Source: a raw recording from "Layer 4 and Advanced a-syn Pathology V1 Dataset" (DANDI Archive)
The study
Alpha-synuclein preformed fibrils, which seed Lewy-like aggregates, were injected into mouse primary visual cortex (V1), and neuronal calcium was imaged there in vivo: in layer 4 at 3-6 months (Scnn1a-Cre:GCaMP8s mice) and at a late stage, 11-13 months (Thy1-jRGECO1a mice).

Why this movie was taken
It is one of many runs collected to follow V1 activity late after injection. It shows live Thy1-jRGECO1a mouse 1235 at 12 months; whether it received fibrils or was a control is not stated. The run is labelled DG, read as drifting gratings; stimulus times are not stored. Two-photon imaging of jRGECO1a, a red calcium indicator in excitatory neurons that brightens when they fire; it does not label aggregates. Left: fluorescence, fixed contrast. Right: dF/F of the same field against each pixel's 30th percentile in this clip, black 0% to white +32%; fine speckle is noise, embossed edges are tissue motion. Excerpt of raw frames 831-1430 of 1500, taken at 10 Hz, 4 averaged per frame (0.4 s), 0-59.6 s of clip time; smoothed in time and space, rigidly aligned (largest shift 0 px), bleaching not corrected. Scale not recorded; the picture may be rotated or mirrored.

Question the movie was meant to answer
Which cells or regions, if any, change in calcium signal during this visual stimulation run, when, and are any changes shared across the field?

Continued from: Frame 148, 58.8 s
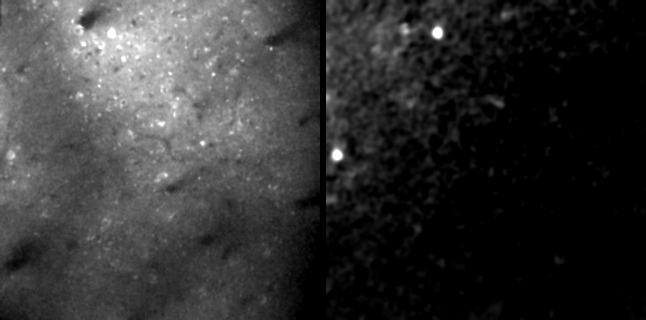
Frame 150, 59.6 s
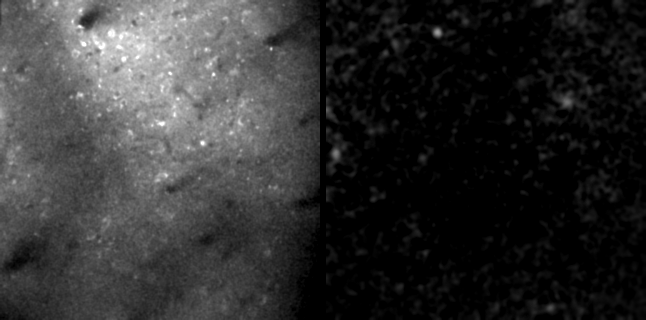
The strongly active V1 neurons stop or slow firing and decay together as the shared signal passes through another low. The two brightest saturate the scale at 58.8 s, cover about half the area by 59.2 s, and remain only modestly above their surroundings at 59.6 s; the third, weaker source near one of them has gone by 59.2 s. This graded fall resembles the first neuron's decay and fits calcium clearance. Their parallel timing, after weaker episodes together near 37.2, 46.8 and 55 s, favours common drive, though so few episodes cannot prove it. The edge neuron's signal also becomes elongated and shifts slightly, so movement may speed its apparent loss.

The shared signal is nearly gone by 59.2 s, with a trace left on the edge neuron's side. By 59.6 s a faint recovery begins on the opposite flank, which fell first. It contains a diffuse source already visible as a small spot at 59.2 s, perhaps a weakly active cell. Recovering neuropil input could explain this order, but tissue tilt remains a live alternative. The elongated signal from 58.8 s vanishes within 0.4 s; its shape beside a vessel suggests motion, but such speed alone would also suit a fast calcium decay.

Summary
V1 pyramidal neurons carry jRGECO1a in their cell bodies and in the neuropil. Spiking admits calcium and brightens the indicator, which in Thy1-jRGECO1a V1 cells halves within about 0.11-0.18 s after firing [PMC6181368]. Over 59.6 s, brief, scattered transients in single neurons overlaid irregular field-wide swings. Several neurons fired repeatedly: one beside a vessel-like streak at 0.0, 6.4, 18.0 and 56.8 s, and weakly at 9.6 s; another at 26.0, 29.6, 34.0, 42.8, 50.8 and 56.8 s. One stayed visible from 21.2 to 24.4 s. Neighbours often took turns (12.4-14.8, 46.4-51.6 s). Many cells were active together at 22.4-22.8 s, and at least six at 42.8 s. Two distant neurons saturated the scale at 58.0-58.8 s, then decayed together; they had been weakly active together near 37.2, 46.8 and 55 s.

The shared signal repeatedly rose (4.0, 6.4, 10.0, 16.0, 22.4, 43.2, 56.8 s) and fell below baseline almost everywhere (5.2, 9.2, 17.2, 20.8, 41.2 s). The swing is nearly proportional to resting fluorescence, and vessels change about two thirds as much as surrounding tissue, so added screen light is unlikely. Neuropil activity fits best; small shifts in depth cannot be excluded. The strong late rises show that bleaching does not dominate.

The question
The movie answers it partly. Individual cells clearly change: the repeating cells above, the group at 10.4-10.8 s, which brightened as the shared signal fell, and the pair at 58.0-59.6 s. Changes are also shared across nearly the whole field, seen in the contrast between 9.2 and 10.0 s, or 41.2 and 42.8-43.2 s. The leading region varies, and vessel contrast does not track the swings, which favours changing neuropil input over focus. Early falls were about 4 s apart (0.8, 4.8, 8.8 s), but later ones were irregular. Similar fast swings occur in another grating run of this mouse and in grating runs of two others, are weak in a spontaneous run of a fourth mouse, and are weak in this mouse at 13 months. That is compatible with visual drive but does not prove it. Without stimulus times, no response can be called visual, and without the treatment, nothing can be attributed to alpha-synuclein.

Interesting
1. Some neurons fired while the shared signal fell or was low (10.8, 16.8, 18.0 s). Their output may be partly independent of local neuropil; in other mouse V1 recordings, neuropil is far more coherent across the field than cell firing [PMC5519560]. I am fairly confident of the local signals, less so of the independence. Neuropil-subtracted traces, a calcium-independent reference channel and pupil and running records would test it.

2. Neighbours fired in turn, and sites recurred, while two distant cells repeatedly shared episodes. Orientation preference in mouse V1 is mostly mixed, with only weak clustering [PMC4974656], so near cells may differ and far cells may match; a spontaneous sequence is the alternative. Confidence is moderate for separate cells and low for tuning; aligning repeated trials to a stimulus log would distinguish these.

3. Many bright puncta stayed bright through the shared lows, with little matching dF/F, while some cells look ring-shaped, as expected when the indicator is excluded from the nucleus. The puncta may be lysosomal jRGECO1a, which co-localizes with LAMP-1 in mouse V1 [PMC4846379], or age-related lipofuscin; confidence is low. Emission spectra and LAMP1 staining would separate these, and phospho-synuclein staining could test any link to pathology.

